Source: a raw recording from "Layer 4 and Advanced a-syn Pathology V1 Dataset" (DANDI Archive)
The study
Alpha-synuclein preformed fibrils, which seed Lewy-like aggregates, were injected into mouse primary visual cortex (V1), and neuronal calcium was imaged there in living mice, in layer 4 at 3-6 months after injection and, in another mouse line, at a later stage.

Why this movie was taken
It is one of many routine recordings, not chosen for what it shows. It is a spontaneous activity run in live Scnn1a-Cre:GCaMP8s mouse 1101, 5 months after injection; whether this mouse got fibrils or was a control is not stated. Two-photon imaging of GCaMP8s, a calcium indicator mainly in layer 4 excitatory neurons, brighter when they fire; aggregates are not labelled. Left: fluorescence, fixed contrast. Right: same field, dF/F above each pixel's 30th percentile in this clip, black 0% to white +108%; fine speckle is noise, embossed edges are tissue motion. The clip is raw frames 2360-2959 of 3000 (10 Hz), 4 averaged per frame, 150 frames, 0 to 59.6 s, so faster events are blurred. Frames were rigidly aligned and smoothed; bleaching was not corrected. Scale not recorded; the view may be rotated or mirrored.

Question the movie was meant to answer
What spontaneous calcium activity do neurons in this V1 field show, in which cells, when, and how coordinated is it?

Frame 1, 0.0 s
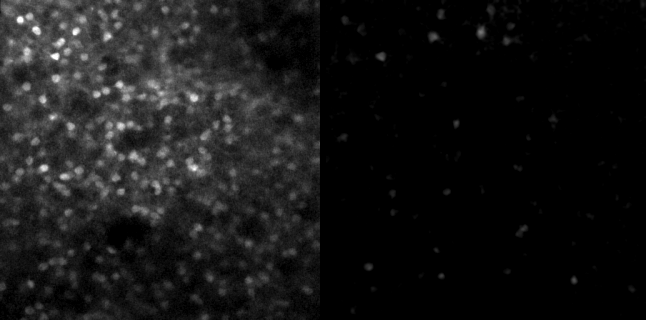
These are excitatory neurons of mouse primary visual cortex, mostly layer 4 cells that express GCaMP8s through Scnn1a-Cre. The many small, closely packed round somata sit in a diffuse glow that probably comes from their dendrites and axons plus out-of-focus cells. The dark gaps free of somata are probably blood vessels, or their shadows where darkening is broad. Layer 4 receives the main visual input from the thalamus, but its cells also excite one another and are restrained by local inhibitory neurons, so they fire without a stimulus. Each spike opens voltage-gated calcium channels; calcium binds GCaMP8s and brightens the soma, then is pumped out over a fraction of a second or longer. The experiment asks which cells fire spontaneously, and whether together or independently, in a cortex where alpha-synuclein aggregates could disturb synapses and excitability; this mouse's treatment is unknown.

At this moment the network is in a sparse, low-activity state. A few dozen scattered somata at most rise above their own baselines, mostly weakly, with the strongest few toward one edge, while most cells stay near baseline. Bright somata in the raw image need not be active, since resting brightness also reflects indicator expression and depth. One frame cannot show whether these signals are rising or decaying.

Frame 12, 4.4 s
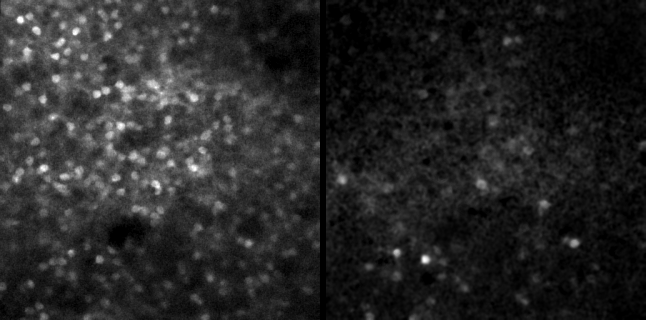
The network is leaving its sparse state for a broader, partly shared rise in activity. For about 2.4 s only scattered, weak somatic signals and faint diffuse flickers come and go. From 2.8 s a diffuse increase appears, patchily and at first mainly on one side; it dips at 4.0 s and by 4.4 s covers much of the field. It probably reflects calcium in many dendrites and axons, plus out-of-focus cells, as shared input arrives.

Only a few somata respond strongly. One flares at 3.6 s and is already dimmer at 4.4 s, when two cells near the large dark gap become the brightest, so strong firing is staggered rather than synchronous. Several cells active at the start have faded.

The tissue is almost at its resting position at 2.8 and 4.4 s, and a brief sideways displacement at 3.2 s brings little diffuse signal, so movement explains the rise poorly. Arousal could be behind the shared input, since in other work it depolarizes V1 at running onset [PMC5883328], but behaviour is not reported here.

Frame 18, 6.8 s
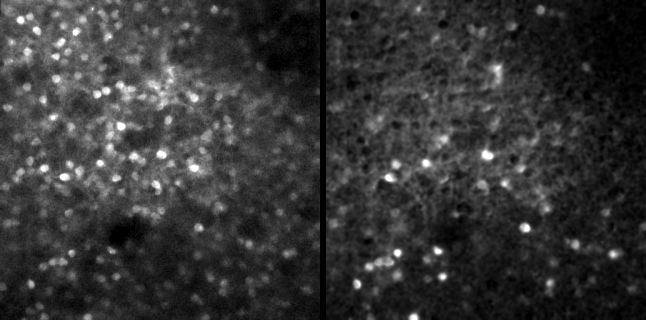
The network quietens, then enters a stronger, more widely shared bout of activity. The diffuse signal peaks at 4.8 s and has fallen to less than half by 5.6 s, so the earlier rise was a brief episode rather than a lasting change of state. Firing does not stop: near the large dark gap one of the two cells fades while its neighbour brightens and stays active, two adjacent cells at one edge flare around 5.6 s, then dim, and a cell at the tissue edge becomes bright and stays so.

At 6.4 s the diffuse signal returns, strongest where labelled cells are dense, and by 6.8 s roughly 20 scattered somata are bright. This order fits shared input, perhaps thalamic or arousal-related, reaching many dendrites and axons and driving only some cells strongly, with local excitation possibly adding to it. Most somata still respond weakly or not at all.

The tissue is slightly displaced, but by no more than at 4.8 s, when the diffuse signal was much weaker. The resting somata stay sharp, so a focus shift is a poor explanation for the bout.

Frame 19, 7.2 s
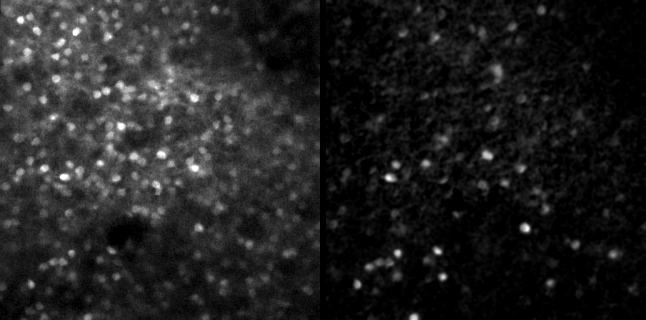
The shared part of the bout ends abruptly, while the cells it engaged stay active or are still clearing calcium. Within one 0.4 s step the diffuse signal falls almost to baseline across the field, yet largely the same 20 or so somata remain bright, and no strong new cell joins them. The common input has probably stopped. Calcium decays faster in proximal dendrites than in the larger soma [PMC6664352], which could help explain why the diffuse signal goes first.

The somata fade unequally. The brightest cell of a close pair barely dims, so it may still be firing. A few cells near the large dark gap lose some signal but stay among the brightest, while several others drop clearly. Some of that dimming is simply loss of the diffuse light overlying them.

The tissue holds almost the same position across the drop, so it does not look like a return to focus. The persistent somata remain the firmest evidence of firing.

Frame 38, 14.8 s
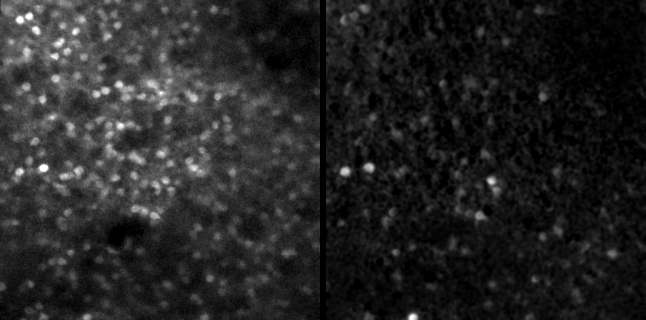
Strong firing is sparse again and passes between small, changing sets of cells, while a moderate diffuse signal comes and goes. Most of the bout's cells have dimmed by 8.4 s, including the bright close pair, as expected once spiking stops and calcium is cleared. A few outlast it: one mid-field soma stays elevated until about 12.4 s, and one at the tissue edge is bright throughout, so these probably keep firing, since GCaMP8s should decay well within that time.

Other cells then take turns. Several in the dense band flare around 9.2-9.6 s, two of them neighbours; another soma becomes the strongest by 11.2 s and is still bright at 14.8 s, when the cell beside it, already active at 8.4 s, brightens again. This suggests partly independent drive, perhaps through local excitatory connections, though adjacency alone cannot show that.

The diffuse signal is back by 8.0 s and persists, fluctuating, until 12.4 s. It is absent at 13.2-14.0 s and returns at 14.4 s. That return recruits few strong cells and comes with the tissue almost at its resting position, so it probably reflects weak shared activity in dendrites and axons rather than movement.

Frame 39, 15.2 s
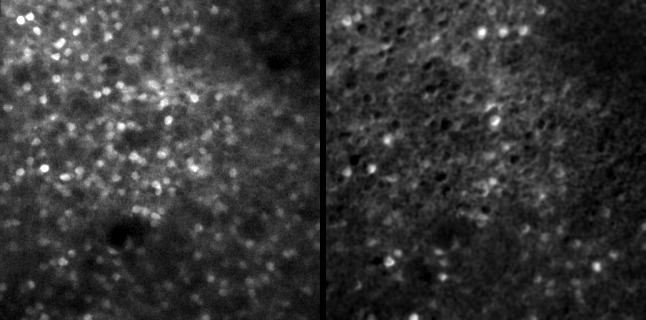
The network enters another shared bout, which this time recruits largely different cells. Within one 0.4 s step the diffuse signal rises across the part of the field where labelled cells are dense, and several somata that were near baseline become bright: three in a row near one edge, one mid-field cell, and a few beyond the large dark gap. Meanwhile one of the two neighbours from the previous sparse phase dims clearly while the other holds nearly steady, and the cell at the tissue edge stays bright. Of the 16 or so strong somata, only about three had also been strong in the bout at 6.8 s. A common input, perhaps arousal-related, is probably reaching many neurons, and which ones fire may depend on their other inputs and recent activity.

This onset also coincides with brain motion, seen as paired dark and bright edges on many somata. A shift in depth could carry different cells into focus and others out, so the switch in active cells is provisional. If the new somata keep signalling once the tissue settles, firing becomes the better explanation.

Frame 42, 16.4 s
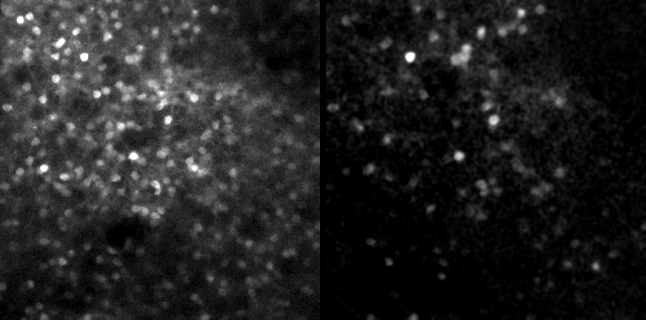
The shared bout breaks up, and strong firing passes to late recruits as the common input probably fades. The diffuse signal falls stepwise over about 1.2 s, slower than the single-step drop at 7.2 s.

A small cluster of adjacent somata starts to brighten at 15.6 s and is distinct by 16.0 s. Also at 16.0 s, two widely separated cells rise from near baseline: one keeps climbing to become the strongest at 16.4 s, so it is probably still spiking, while the other holds steady, with a faint thin process, probably a dendrite, beside it. Delayed recruitment could reflect local excitation or separate inputs.

The embossed edges are mostly gone by 16.0 s, so motion poorly explains these late rises. The mid-field cell from 15.2 s stays bright and the row of three remains visible but dimmer, which supports real firing there. Cells beyond the large dark gap fade, consistent with calcium clearance, though refocusing may contribute.

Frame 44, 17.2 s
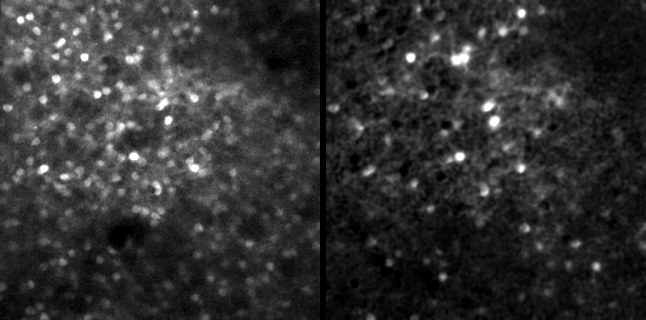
The shared bout resumes, so the apparent break-up at 16.4 s was a lull of under a second rather than its end. The diffuse signal climbs again in two steps, at 16.8 and 17.2 s, probably as common input returns to dendrites and axons.

Firing concentrates in cells already engaged. The small cluster of adjacent somata changes little overall at 16.8 s, then brightens sharply, and the neighbour of the bright mid-field cell rises over both steps until it nearly matches it. Local excitation or shared inputs could link them. A soma nearer the large dark gap becomes distinct only at 17.2 s. The strongest cell of 16.4 s holds its level, and the cell with the process also stays bright, so both probably keep spiking.

Soma-sized dark spots stand out in the raised diffuse signal. These somata are about as bright as in quiet moments, so most are probably weakly active cells surrounded by active processes rather than cells lost from focus. The tissue does move again here, so movement may blur the picture without being its main cause.

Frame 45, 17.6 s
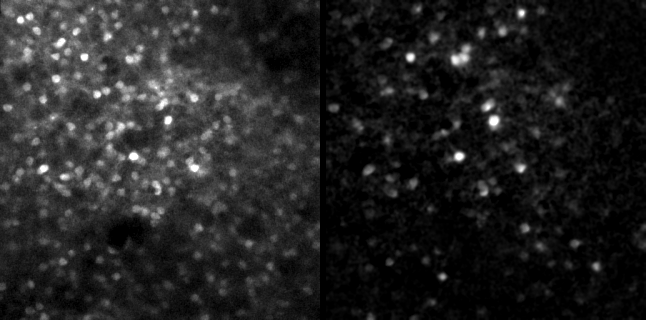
The common input behind the resumed bout probably stops here, leaving activity mainly in the somata it had engaged. The diffuse signal collapses across the field within one 0.4 s step, as at 7.2 s and unlike the stepwise fall before 16.4 s. No strong new cell appears.

The engaged cells then diverge. The bright mid-field cell and the strong soma between it and the large dark gap barely dim, so they are probably still spiking or holding high calcium. The mid-field cell's neighbour and the small cluster of adjacent somata fade clearly, suggesting that their firing has dropped and calcium is being cleared, though losing the overlying diffuse light accounts for some of it. These neighbours therefore share a bout without ending together.

Many of the soma-sized dark spots merge into the darkened surroundings, so whether they were silent or defocused cells stays open. Motion easing may also have sped the diffuse drop.

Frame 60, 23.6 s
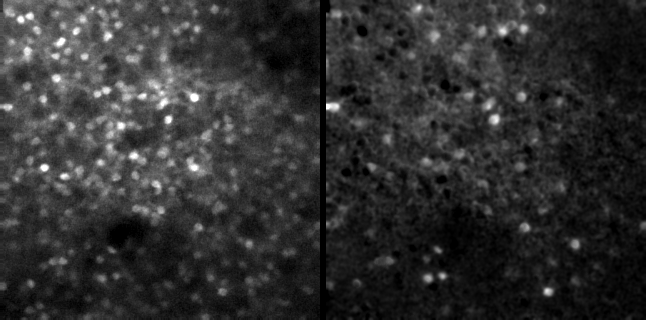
The network keeps firing in small, overlapping groups while brief field-wide surges come and go above it. The diffuse signal rises at 19.6, 21.6 and 23.6 s and is nearly absent at 20.8 and 22.4 s. At 21.6 s the tissue sits still at its resting position, so that surge is probably real activity in dendrites and axons, driven by shared input. The one at 23.6 s comes with a true displacement and is harder to judge. Soma-sized dark spots reappear in many of the same places, but these somata are no dimmer than in quiet moments, so most are probably just less active than the processes around them.

The soma between the mid-field cell and the large dark gap dims by 19.6 s, and the small cluster fades, consistent with calcium clearance. At 20.0 s two cells beyond the dark gap and another nearer the mid-field flare. By 21.6 s the row near one edge, the mid-field pair and another soma brighten, and they remain distinct at 22.4 s. This largely re-engages cells from the 15.2-17.2 s bout, so for several seconds the surges share a core of members. A small depth change over this period may strengthen that impression. At 23.6 s most have weakened, while a few cells beyond the dark gap newly brighten, provisionally because motion has returned.

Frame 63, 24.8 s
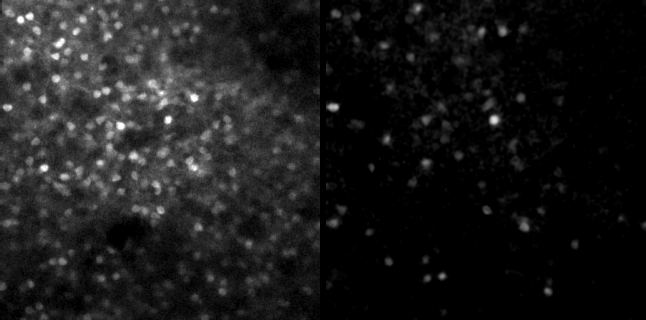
The tissue settles, and about 40 somata, most of them weak, stay above baseline, so real firing continues after the surge. The diffuse signal falls over three steps and is nearly absent by 24.8 s, when the shared drive to dendrites and axons has probably ended.

Two somata between the mid-field pair and the large dark gap flare at 24.0 s. One dims over each of the next two steps, while the other stays strong at 24.4 s and then fades. This fits brief spike bursts followed by calcium clearance. Motion peaks at the same moment, but the signals outlast it, so focus alone is a poor explanation.

The bright mid-field cell brightens again at 24.4 s, as the tissue settles, while its neighbour weakens, so it is probably still spiking. Two of the row of three also persist. Beyond the dark gap, the cells that were provisional at 23.6 s remain visible but dimmer, which makes genuine firing there more likely.

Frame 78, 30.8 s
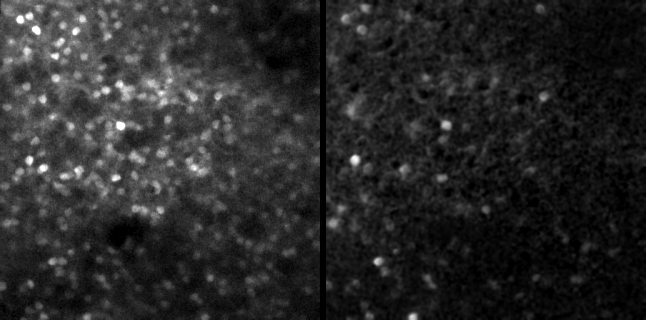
Firing passes almost completely from one small set of cells to another. The mid-field cell that had stayed bright tapers gradually and is near baseline by 28.4 s, and a strong cell at the tissue edge is near baseline by about 27.2 s; their spiking has probably stopped and calcium has been cleared.

New cells join at different times. By 26.8 s a soma between the mid-field site and one edge begins to rise with another closer to the large dark gap, while two cells well beyond the gap become bright. One of these two peaks at 26.4 s and tapers over several seconds, whereas the other stays bright throughout. A cell nearer the edge is strong by 28.0 s, peaks near 30.0 s and is still among the brightest at 30.8 s, when another beyond the gap is flaring.

The tissue stays slightly displaced, most at 28.0 s, while the diffuse signal comes and goes: it is raised from 26.0 to 27.2 s, at 28.4 s and again at 30.8 s, and weak at 27.6 and 29.2 s. The two do not follow each other, so shared activity remains plausible. A lasting focus shift could contribute to the change of cells, but several stay bright as motion varies, so sustained or repeated firing is more likely.

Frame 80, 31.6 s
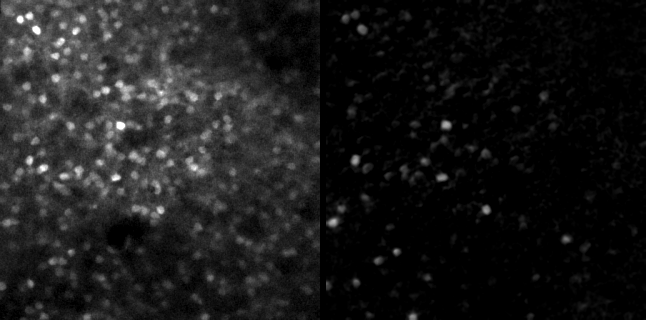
Firing continues in scattered cells while the field-wide surge behind them collapses. The diffuse signal weakens by 31.2 s and is almost gone at 31.6 s, although the tissue is as displaced then as at 31.2 s. The collapse therefore probably reflects falling activity in dendrites and axons rather than a return to focus.

The somata turn over individually. Beyond the large dark gap, the cell that was flaring at 30.8 s fades over both steps, as after a brief burst, while a near neighbour appears at 31.2 s and persists. A soma beside the gap brightens at 31.2 s and holds, another closer to the mid-field strengthens, and a more distant cell beyond the gap emerges. Gaining or holding against a falling background makes new spiking likely in these cells, although a small focus change remains possible. The strong cell nearer the edge dims in each frame, so its firing has probably slowed, whereas the brightest mid-field soma peaks at 31.2 s and then falls partly because the background is lost. This staggering suggests mostly independent drive rather than one common pulse.

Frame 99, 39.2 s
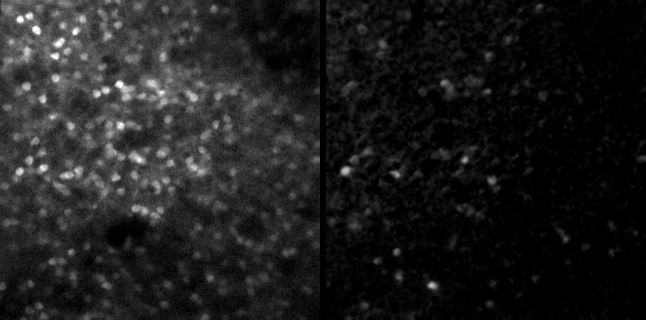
The network drops to a sparse state, then strong firing restarts in a few cells, one after another. By 34.0 s most somata active at 31.6 s, including the brightest mid-field one, are near baseline. The distant cell beyond the large dark gap instead strengthens and stays bright to 35.2 s, so it is probably spiking repeatedly.

From 34.8 s a soma in the densely labelled band flares, with a weak glow beside it that could be neighbouring cells or processes. A cell beyond the gap, active at 31.6 s, fires again at the same time. A cell near one edge peaks around 37 s. All three then fade gradually. Calcium still raised seconds later suggests tapering firing, since GCaMP8s should decay faster. By 39.2 s another cell beyond the gap is among the strongest.

Brief diffuse rises come at 32.4, 34.8, 36.4 and 38.4 s, roughly two seconds apart. The flares of 34.8 s and about 36.4 s begin with such rises, so shared input may help trigger them, yet they outlast the diffuse signal, which is gone at 35.6 and 37.2 s. A soma that brightens from 36.0 s borders a dark spot. That spot is its neighbour near its own resting level, so the brightness is probably real firing beside a quiet cell, though a slow depth change cannot be excluded.

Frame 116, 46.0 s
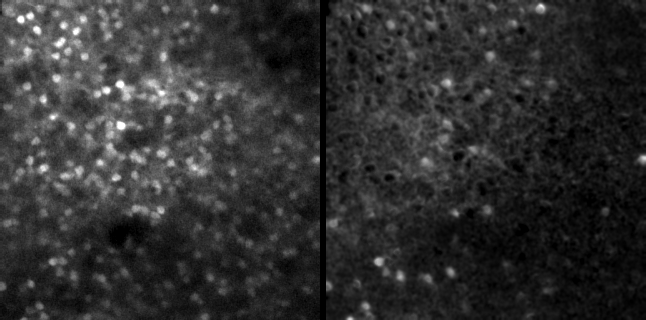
The network nearly falls silent, then restarts in scattered cells before another field-wide surge. At 40.4 s only weak somatic signals remain and the diffuse signal is almost absent, so common drive is probably minimal. Individual cells then fire separately: a soma in the densely labelled band brightens at 41.6-42.0 s and is weaker by 42.4 s, when another toward one edge flares, then largely fades by 43.6 s, like a brief burst followed by calcium clearance.

Beyond the large dark gap, a different set builds gradually. One cell stays bright from about 42 s, a pair at the tissue edge appears by 43.6 s, another strengthens by 44.8 s, and a further soma is strong by 46.0 s. This staggered, sustained activity suggests repeated spiking, perhaps with some shared local input.

At 46.0 s the diffuse signal spreads widely, strongest where labelled cells are dense, as the tissue shifts unevenly. Soma-sized dark spots stand out in it, but most of these somata are a little brighter than in quiet moments, so they are probably cells less active than their surroundings. Shared dendritic and axonal activity therefore probably makes up much of the surge, with movement distorting it.

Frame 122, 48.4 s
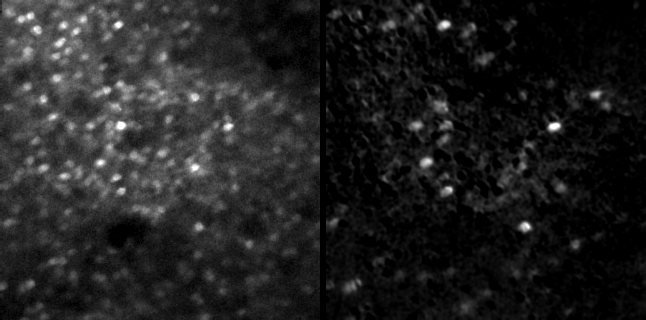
The network fires a strong, staggered bout in which the leading cells change within about two seconds. At 46.4 s the diffuse signal peaks with embossed edges, and one soma in the densely labelled band flares. By 46.8 s a nearby soma and several toward one edge are bright, while the diffuse signal falls, first in the sparsely labelled half. Cells brightening against a falling background are probably spiking, perhaps under shared input to the band.

Recruitment then reaches the sparser side: one cell flares at 47.6 s and stays bright, a pair beyond it emerges at 48.0 s, and another level with the large dark gap appears at 48.4 s. Meanwhile the second band soma fades, consistent with calcium clearance, whereas the first declines slowly and probably keeps firing. The group beyond the gap has largely faded.

This sequence could be spreading excitation or separate inputs. Motion increases again late, so tilt or refocusing may contribute, especially for the crescent-shaped mid-field signals.

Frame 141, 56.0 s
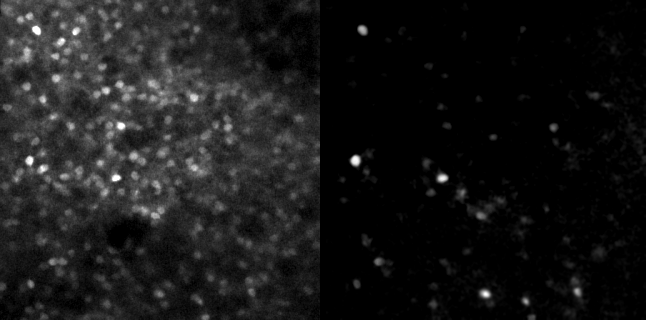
The network settles into a sparse state, then a few cells in the densely labelled region begin sustained firing about a second before the next field-wide surge. By 49.6 s most of the distortion and the diffuse signal are gone, and the two strong cells on the sparser side stay bright before fading over several seconds, so their spiking is probably tapering. The crescent-shaped mid-field signals at 48.4 s partly resolve into weak round somata, so motion had exaggerated modest real activity.

A soma near one edge is faint at 50.8 s and strong by 51.6 s. A mid-field soma above the large dark gap begins with it at 51.2 s and is strong by 52.4 s. At 52.8-53.2 s the diffuse signal rises and about 25 somata are active, including others in the dense band and beyond the gap, so a shared input probably joins the firing already under way. The diffuse signal is gone by 53.6 s, but the first two cells stay bright to 56.0 s, as do a third soma in the dense band and a cell beyond the gap that strengthen during and after the surge. They are probably spiking repeatedly, since GCaMP8s should otherwise decay.

A smaller diffuse rise at 54.8 s is gone by 55.2 s, with little displacement, so neuronal processes are its likelier source. The staggered onsets still suggest largely separate drive, with brief shared input added.

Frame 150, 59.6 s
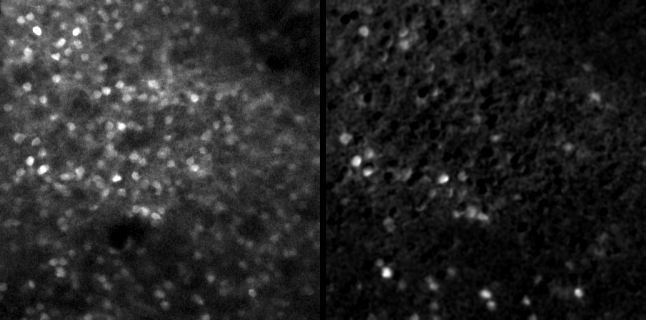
The network keeps its sustained firing in the same few cells, then recruits their neighbours as another shared surge begins. The edge soma, the mid-field soma above the large dark gap and a cell beyond the gap stay bright, so they have probably spiked repeatedly for several seconds. The third dense-band cell fades steadily after 56.8 s, fitting tapering spikes and calcium clearance.

By 59.2 s two cells beside the edge soma brighten, one of them more strongly by 59.6 s, and another beyond the gap flares; all persist at 59.6 s. Local excitation or shared input could explain this small group. A further soma near it appears only at 59.6 s and is less certain.

A weak diffuse rise at 56.4-56.8 s was gone by 57.2 s. The final one is clearest on the sparser side at 59.2 s and includes the dense band by 59.6 s, with soma-sized dark spots. The tissue is displaced, but no more than at 58.4 s, when there was no diffuse signal, so displacement alone does not account for the surge and real activity in dendrites and axons probably contributes. The clip ends before the tissue settles, leaving the latest recruits provisional.

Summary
Layer 4 excitatory neurons receive thalamic input, excite one another and are restrained by local inhibition, so they can fire without a stimulus. GCaMP8s reports the calcium that enters with their spikes. Here, strong firing stayed sparse and moved between changing sets of cells: about 140 somata flared clearly at some time, but at most about 34 of them were active at once. Brief field-wide diffuse rises came at 4.8, 6.8, 9.2-12.4, 15.2, 17.2, 19.6, 21.6, 23.6, 26.4, 28.4, 30.8, 38.4, 46.4 and 53.2 s, with weaker ones between and another starting at 59.2 s. Each engaged only a minority of somata strongly, their onsets and decays were staggered, and the somatic signals typically outlasted the diffuse one. Near-quiet periods came at 33-34 and 40.4 s. Some cells flared briefly, while others stayed bright for seconds, probably through repeated spiking, as from about 51-52 s to the end.

The diffuse rises probably reflect shared activity in dendrites and axons. Their size follows tissue displacement only weakly (correlation about 0.2), and the one at 21.6 s came with the tissue still. Soma-sized dark spots within most of them are cells that brighten less than their surroundings, not cells that lose light. Movement matters most at 23.2-28.0 s and 46.0-48.8 s, clearly distorting the image at 47.6-48.8 s, and small depth changes cannot be excluded elsewhere.

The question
The movie answers much of it. It shows sparse spontaneous activity in scattered somata across the field, including the dense band and the sparser tissue beyond the large dark gap. The active set changes over seconds: compare 14.8, 23.6, 39.2 and 59.6 s. Persistence at 7.2, 24.8 and 49.6-56.0 s, when the diffuse signal is low or falling, supports real firing.

Coordination is weak among somata and stronger in the diffuse signal. Somatic traces are on average only slightly correlated (about 0.04, against zero when shifted in time), with little dependence on distance over most of the field. A few neighbouring groups are co-active. Averaging to 0.4 s hides spike order, and a cell active through most of the clip would look quiet in dF/F. Behaviour was not reported, so arousal is only a possible cause. Nothing here can be attributed to alpha-synuclein, since treatment is unknown.

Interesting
Surges between 15 and 25 s share members: of 16 strong somata at 15.2 s, 9 or 10 are strong again at each of 17.2, 21.6 and 23.6 s, including the row of three near one edge and the mid-field pair. Only about three of them had been strong at 6.8 s and none is at 30.8 s. This could be an assembly that is excitable for some ten seconds. Confidence is low to moderate, because a small depth change over the same period could favour the same cells. A static red marker or volumetric imaging, with running and pupil tracking, would test it.

Several cells stay bright for seconds (one soma to about 12.4 s; three or more from about 52 s), well beyond expected indicator decay. This suggests sustained spiking, or altered excitability or calcium clearance. I am fairly sure of the persistence but not its cause. Targeted electrical recording during imaging, in fibril and control mice, would separate these.

The field-wide signal rises and falls together while few somata fire strongly. In layer 2/3 of V1, neuropil is likewise far more coherent across the field than cell bodies are [PMC5519560], which may mean that widespread input is filtered by each cell. Confidence is moderate that the signal is neuronal. Soma-targeted GCaMP, and separate imaging of thalamic and local axons, would show whose processes carry it.

